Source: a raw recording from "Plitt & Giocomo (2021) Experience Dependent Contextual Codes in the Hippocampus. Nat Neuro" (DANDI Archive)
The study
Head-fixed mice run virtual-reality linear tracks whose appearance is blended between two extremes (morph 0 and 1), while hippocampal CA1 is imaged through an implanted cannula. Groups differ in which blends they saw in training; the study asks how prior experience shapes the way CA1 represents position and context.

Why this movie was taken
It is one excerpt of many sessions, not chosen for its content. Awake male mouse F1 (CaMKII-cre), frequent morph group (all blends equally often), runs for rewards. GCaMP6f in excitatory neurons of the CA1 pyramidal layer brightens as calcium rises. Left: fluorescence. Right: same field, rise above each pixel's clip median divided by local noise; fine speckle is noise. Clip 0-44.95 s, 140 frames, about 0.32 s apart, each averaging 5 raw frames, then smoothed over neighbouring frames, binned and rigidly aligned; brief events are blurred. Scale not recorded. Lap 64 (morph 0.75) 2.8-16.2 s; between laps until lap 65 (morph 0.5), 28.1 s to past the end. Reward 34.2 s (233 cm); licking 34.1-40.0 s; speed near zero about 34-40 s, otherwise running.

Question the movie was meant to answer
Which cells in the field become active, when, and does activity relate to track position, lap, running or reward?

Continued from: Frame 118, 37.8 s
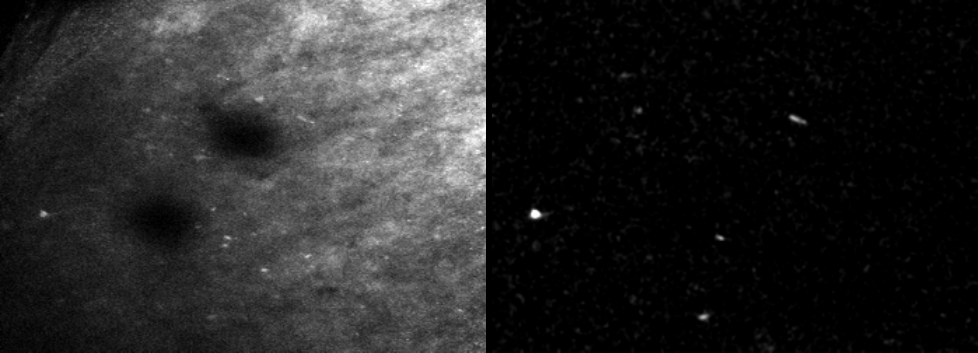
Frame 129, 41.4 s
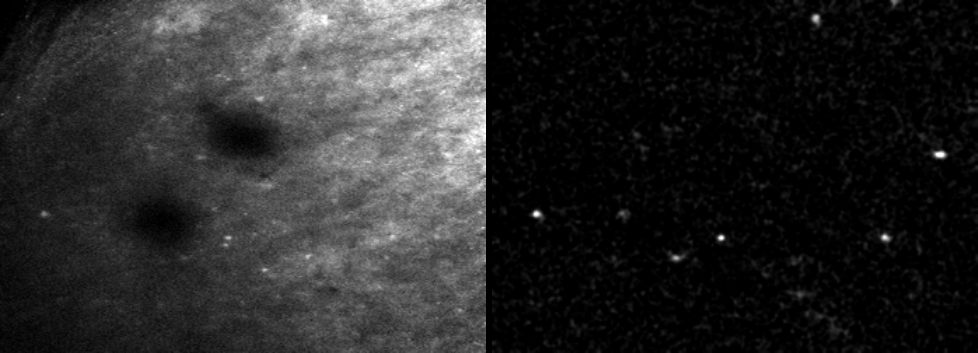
Turnover of active CA1 neurons stays slow while the mouse is still, apart from one small group, and a different set switches on as it runs again. The elongated cell and the one far below fade to near baseline by 39.1 s. At 38.5 s three signals near the upper dark patch appear together: two at its edge peak at 38.8 s and are lost by 40.1 s, while a cell with a thin, probably dendritic, process stays strong to 40.1 s. Their joint onset at a fixed place shows that a new position is not required; a rest-related population event is possible.

By 40.7 s, after licking ends and running resumes, two far cells have emerged from noise; one is very bright, and the other strengthens by 41.4 s, when further cells join. Movement or new positions could drive them.

The outlying cell and the small spot beside the lower patch remain active, so neither needs licking or immobility. The outlying cell rises a third time near 40.3 s, which favours repeated firing over slow clearance of one event. The small spot has stayed raised without falling to baseline, so continued firing, slow clearance or abnormal calcium handling remain possible for it.

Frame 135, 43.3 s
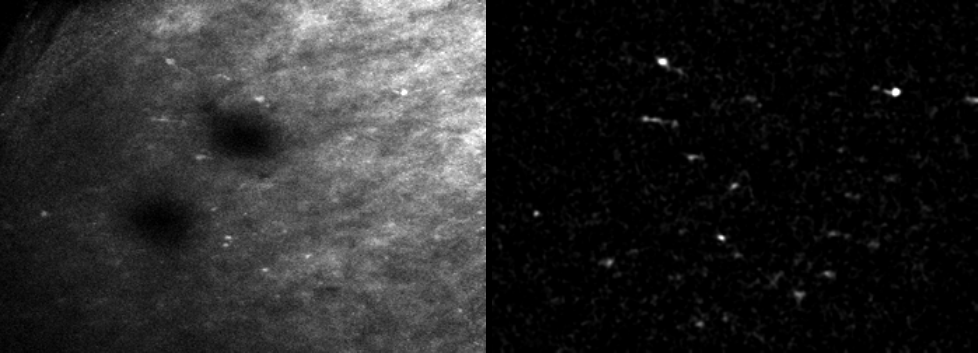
The CA1 neurons that came on as running resumed switch off in turn, and a new set replaces them farther along lap 65. The very bright far cell is nearly lost by 42.0 s, while its slower companion fades after that. The cell at the edge of the field beyond the upper dark patch peaks around 41.7 to 42.0 s and is gone by 43.0 s. It is the same cell that stayed bright from 20 to 22 s between laps, and it was silent on lap 64, so its firing is not confined to this stretch of track. A brief cell below the patches peaks around 42 s. These staggered endings argue against one shared movement-onset signal and fit successive fields, though neither position nor time is separated here.

The strongest newcomer appears at 42.4 s. Its process, probably a dendrite, is clearest at 42.7 to 43.0 s and drops to half by 43.3 s while the soma stays bright, as in earlier cells. At 43.3 s another neuron with a thin tail and a separate thin process appear together near the upper patch.

The outlying cell finally weakens after about 8 s that included three separate rises, so it probably fired repeatedly rather than clearing one event slowly. The small spot beside the lower patch persists.

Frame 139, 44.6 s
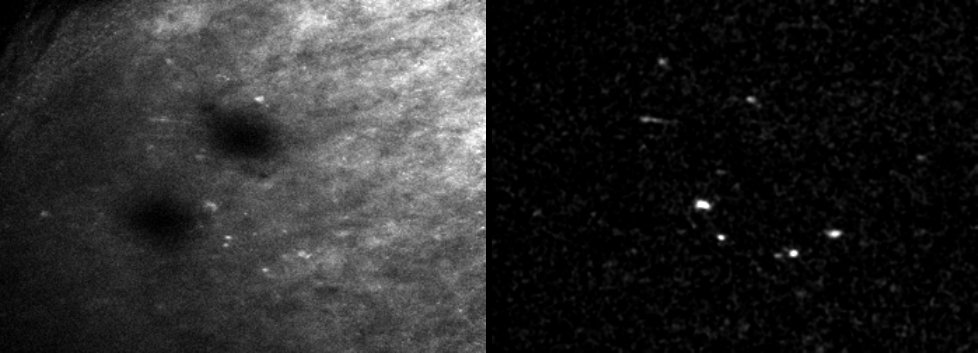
The CA1 neurons near the upper dark patch switch off while three others take over farther along lap 65, as the mouse runs on. The cell that led at 43.3 s is lost by 44.3 s. The tailed neuron loses its tail by 44.0 s and fades by 44.6 s. The separate thin process peaks slightly later, around 44.0 s, so it probably belongs to another neuron, perhaps one whose soma lies out of focus. The same process lit near 6 s on lap 64, at about 155 cm against 380 cm now, so it does not repeat at one place.

One far cell is strong by 44.0 s and another by 44.3 s, while a cell beside the lower patch climbs from 43.7 s to become the brightest, probably still firing. It lies about one soma length from the early-lap cell and is a different neuron, silent until now. The second far cell fired strongly on lap 64 near 200 cm and only weakly near 420 cm, whereas now it is strong beyond 380 cm; that could be a shift with the blend, two fields, or variable firing.

Reward is 10 s past and licking over, so neither drives these onsets directly. Successive fields remain plausible, but showing tuning to position or morph needs repeated laps.

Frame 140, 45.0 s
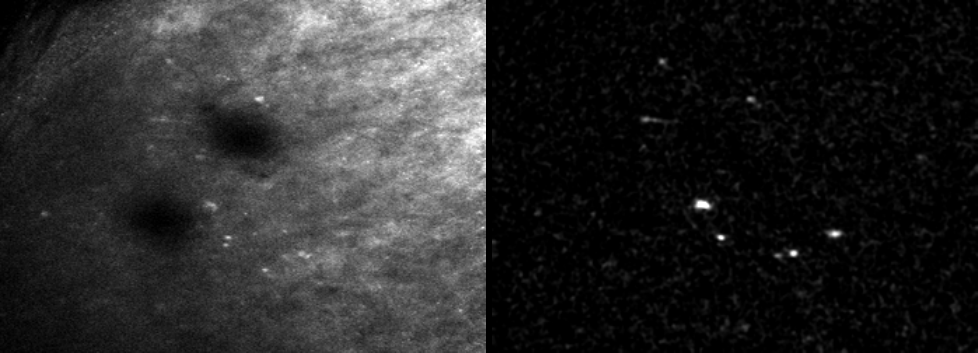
The same CA1 neurons stay active as the clip ends; no new cell clearly switches on in this last third of a second. The cell beside the lower dark patch is still the brightest, so it is probably still firing, and a faint thread below it in both frames could be its dendrite. The two far cells look slightly dimmer, too small a change to show that firing has stopped, and frame smoothing also makes adjacent frames alike.

The small spot under the leading cell has now stayed raised for about 17 s, having climbed gradually from just before lap 65 to a plateau near 33 s. It held through running, reward and running again, so a single narrow place field does not explain it.

Across the clip, sparse sets of cells took turns on the track, between laps and at rest. A few cells fired at the same place on both laps, while others moved or fired on one lap only, and neither running, reward nor licking alone accounts for the activity. One full lap and one partial lap at different blends cannot separate position from time, context or chance.

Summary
CA1 pyramidal neurons receive excitation from CA3 and entorhinal cortex, while local inhibition keeps most of them quiet. Spiking admits calcium, which GCaMP6f reports as a fast rise and slower fade. Throughout the clip, small, scattered sets of cells took turns. Between laps (0 to 2.8 s) about ten were active. During lap 64 (2.8 to 16.2 s), successive groups came on near 6, 9 and 10 s, some with thin processes. Activity then fell to a lull at 14.6 s, broken by one strong cell at 15.5 s. A new set appeared at the lap's end (16.5 s), and turnover continued between laps, with another near-silence at 23.9 s. Lap 65 (from 28.1 s) began sparsely, then recruited strong cells by 30.4 s, several of them neurons from early lap 64. At reward (34.2 s) approach cells faded and a few others came on, some lasting 2 to 3 s or more while the mouse stood still. Running resumed around 40 s with different cells, and turnover continued to the end.

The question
Partly. The movie shows which cells brighten and when, to within about a third of a second. Cells came on at roughly 4 to 5 per second during most running on the track, but about 2 per second between laps at a similar speed and while standing still, so being on the track matters more than running itself. Late lap 64 was also sparse, and there is only one long between-lap period. Lap 65 reaches about 430 cm, so positions can be compared. Two strong cells repeated within 10 to 20 cm (near 65 to 75 cm and near 140 cm), and a weaker one near 165 cm. Others active on both laps peaked 80 cm or more apart, and most fired on one lap only. Over the 17 cells clearly active on both, matching positions were no commoner than when cell identities were shuffled. So place fields are supported for individual cells, not for the population, and remapping with the blend, unreliable firing and chance remain open. Cells coming on around reward (34.3 to 34.9 s) were silent or weak when the mouse ran past the same spot on lap 64, which argues against location alone; reward, licking and stopping still coincide. Tuning needs traces from the same cells over many laps.

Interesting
1. *Long signals in spots with visible baseline.* The outlying cell stayed active about 8 s with three separate rises (35.6, 37.8 and 40.4 s), which suggests repeated firing. The small spot beside the lower patch climbed gradually from about 27.5 s and stayed raised about 17 s, more like abnormal calcium handling or very prolonged firing. Both also stand out in plain fluorescence when not detected as active (20.0 s). The durations are fairly certain, the causes are not. Test with simultaneous electrical recording, or check health and nuclear GCaMP in histology.

2. *Processes that vanish before somata.* Thin processes light with cell bodies and fade first. In four of five neurons measured the process fell to half its own peak sooner than the soma (1.3 against 2.3 s in the longest, from 10.0 s), so weak signal alone does not explain it. Faster dendritic clearance is likely, though continued somatic signal or indicator saturation could add. Moderately sure they are dendrites. Test with z-stacks, sparse labelling and faster imaging.

3. *Neighbours firing in succession.* Close pairs hand over (7.1 to 8.1 s, 12.9 to 14.2 s), and the first pair kept its order on lap 65 (30.7 to 31.7 s) although both fired about 80 to 100 cm earlier. They might share input or belong to one sequence. The order is clear, but a link is speculative, since other work finds CA1 neighbours no more alike in field location (PMC12933062). Test whether nearby pairs do this across laps more than shuffled data predict.

